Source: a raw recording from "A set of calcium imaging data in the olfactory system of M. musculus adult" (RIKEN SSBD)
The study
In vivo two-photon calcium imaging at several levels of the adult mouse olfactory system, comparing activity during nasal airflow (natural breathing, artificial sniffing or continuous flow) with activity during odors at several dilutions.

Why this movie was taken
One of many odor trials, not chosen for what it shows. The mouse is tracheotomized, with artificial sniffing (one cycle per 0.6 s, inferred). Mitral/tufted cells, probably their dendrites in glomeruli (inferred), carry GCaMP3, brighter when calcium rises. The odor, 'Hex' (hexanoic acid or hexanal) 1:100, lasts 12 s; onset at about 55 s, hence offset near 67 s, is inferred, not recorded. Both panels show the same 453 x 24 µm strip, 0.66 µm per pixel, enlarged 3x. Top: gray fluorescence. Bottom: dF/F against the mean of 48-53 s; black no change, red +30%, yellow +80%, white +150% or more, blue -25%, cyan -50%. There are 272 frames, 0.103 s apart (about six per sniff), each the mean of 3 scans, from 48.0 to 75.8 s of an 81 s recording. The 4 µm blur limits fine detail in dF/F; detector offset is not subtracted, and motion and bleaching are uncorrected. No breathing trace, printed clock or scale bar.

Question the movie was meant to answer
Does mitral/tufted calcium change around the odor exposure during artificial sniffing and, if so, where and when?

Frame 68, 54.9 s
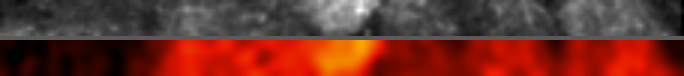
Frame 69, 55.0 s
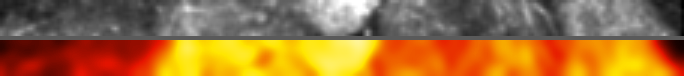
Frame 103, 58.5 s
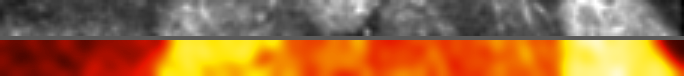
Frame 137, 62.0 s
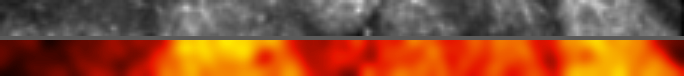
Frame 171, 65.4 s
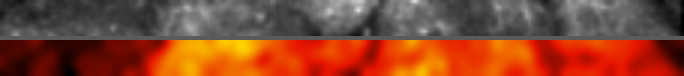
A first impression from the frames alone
The order of glomerular activation changes during one odor presentation: the far-end tuft starts late, then leads each sniff. Seen: in the first odor frame (54.9 s) the brightest tuft has gained about 50% and the far-end tuft only about 25%, a smaller fraction of its later peak. After the first few sniffs the far-end tuft crests about 0.1 s before the near-end-side territory, growing to 0.1-0.2 s as its crests shrink. A fixed receptor delay would not by itself change the order. Inference: sensory adaptation or feedback inhibition shortens each pulse in this tuft so that its crest moves earlier, or residual odor in the mucus brings threshold forward. Phase may then carry adaptation state as well as odor identity.

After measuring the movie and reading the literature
One glomerulus's sniff pulse creeps earlier during odor
In all four repeats from one field in one mouse, the calcium pulses of one odor-input unit in the olfactory bulb came roughly a tenth of a second earlier within each artificial sniff, relative to two neighboring units, by the end of a 12-second odor.

What could not be tested comes first: the cause. There are no raw-rate scans, pump trace, other dilutions or receptor-axon recordings of this tuft, and all four trials come from one field in one mouse.

During 12 s of odor with artificial sniffs, each tuft pulses once per sniff. The first reader proposed that the far-end tuft starts late and then leads.

The late start is narrow. In 4 of 4 trials the far tuft reaches half of its first odor crest after the brightest tuft, by 0.055 s on average, but together with the near-end territory (-0.007 s) and no later than the tufts between.

The growing lead is real for this tuft. From the first 3 s to the last 2-3 s of odor, its lead over near-end tissue grows by 0.07-0.09 s and over the brightest tuft by about 0.10 s, in 4 of 4 trials, with fit errors near 0.01 s. Crest times agree, and the shift is uniform across the tuft. Growth against the two middle tufts is smaller, 0.02-0.07 s, because they too drift slightly earlier.

The order change is weaker than the title says. In plain air the far tuft already leads both near-end and brightest tissue, in 4 of 4 trials. Odor therefore begins with about the usual lead over near-end tissue and increases it. Only against the brightest tuft does order change: behind on the first pulse, level for a few sniffs, then ahead by more than in air.

Could processing make this? Simulated tufts with fixed timing, shrinking pulses, unequal decay or saturation, and the same three-scan averaging gave at most 0.027 s of false drift. The excerpt includes the whole exposure, and there is no image shift. Blur and averaging do limit pulse-shape analysis.

Mechanism stays open. Decay-corrected traces lose most drive late in the far tuft's pulse, favoring truncation. Against this, longer assumed decays show an early-phase gain, the brightest tuft also loses drive unevenly without advancing, and all pulse landmarks move together, as earlier drive would predict. The tuft's after-response keeps its lead over the brightest tuft at about 0.2 s, so residual odor is possible.

The record holds no paper, and the likely source was not retrievable. The nearest paper opened reports that adaptation typically delays mitral/tufted responses slightly; others show diverse glomerular adaptation and after-responses. What is left as new is one tuft advancing by a sixth of a sniff within one exposure, a member of a known family.

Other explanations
1. True earlier drive (odor building up in mucus, or threshold brought forward) with shrinking amplitude, about 0.3. For: all four pulse landmarks translate; early-phase gain at longer decay constants; the tuft keeps responding for seconds after offset, with its lead over bright largest then, 0.21-0.25 s at 12.7-15 s after onset, falling to 0.19-0.21 s in 3 of 4 trials (0.213 to 0.216 in trial 2). Against: depends on the assumed decay constant; near, in the same air stream, does not advance.
2. Mixed components of fixed timing (mitral and tufted dendrites, or odor plus airflow drive), the later one fading, about 0.2. The shift is uniform across the tuft, so not spatially separable; air alone is too small and too little advanced (0.1 dF/F). Overlaps with truncation.
3. Artefact, about 0.05. Simulated fixed-phase tufts with shrinking pulses, same sampling, 3-scan averaging, differing decay or saturation: spurious change mean below 0.001 s, SD 0.007-0.010 s, worst of 200 runs 0.017-0.027 s, against 0.07-0.11 s seen. No x-shift. Far-tuft-specific, calcium-dependent indicator kinetics remain untested.

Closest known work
Nearest, opened: PMC4672005 (passages), mitral/tufted spikes in awake mice, sniff 7 against sniff 1. Same: adaptation within one exposure changes amplitude and latency. Different: the median effect is a DELAY (4 ms; 15-24 ms for sharp responses). Left as new: an advance of about 0.1 s in one tuft, growing over a 12 s exposure.
PMC8059884 (passages): glutamate onto mitral/tufted dendrites with 2 Hz artificial inhalation; glomerulus-specific adapting, facilitating and after-offset patterns. Passages read report no progressive phase advance.
PMC7378796 (passages): odor-evoked phase advance in putative mitral cells against baseline; says Iwata 2017 found phase advance with faster airflow. Not drift during sustained odor.
PMC12236928 (passages): early-activated glomeruli across concentrations; no drift over sniffs in passages read.
PMC3610170, PMC6597857 (passages): sniff-locked timing; the latter uses spaced single inhalations.
PMC4585128 (abstract only): habituation after 30 s odor, amplitude only.

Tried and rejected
Far tuft late against all others at onset: rejected. Order reversal against near: rejected, the lead is already there in air in 4 of 4 trials. Sub-region of the tuft: rejected. Overlapping decay, saturation, sampling beat: rejected by fixed-phase simulation. Whole-pulse translation as proof of true advance, and early-drive preservation as proof of truncation: neither decisive. Clipping: up to 5% of far/near pixels and 18% of bright pixels in a frame; the far-near shift does not depend on bright. Circular means printed for other tufts in a check wrap and were not used.

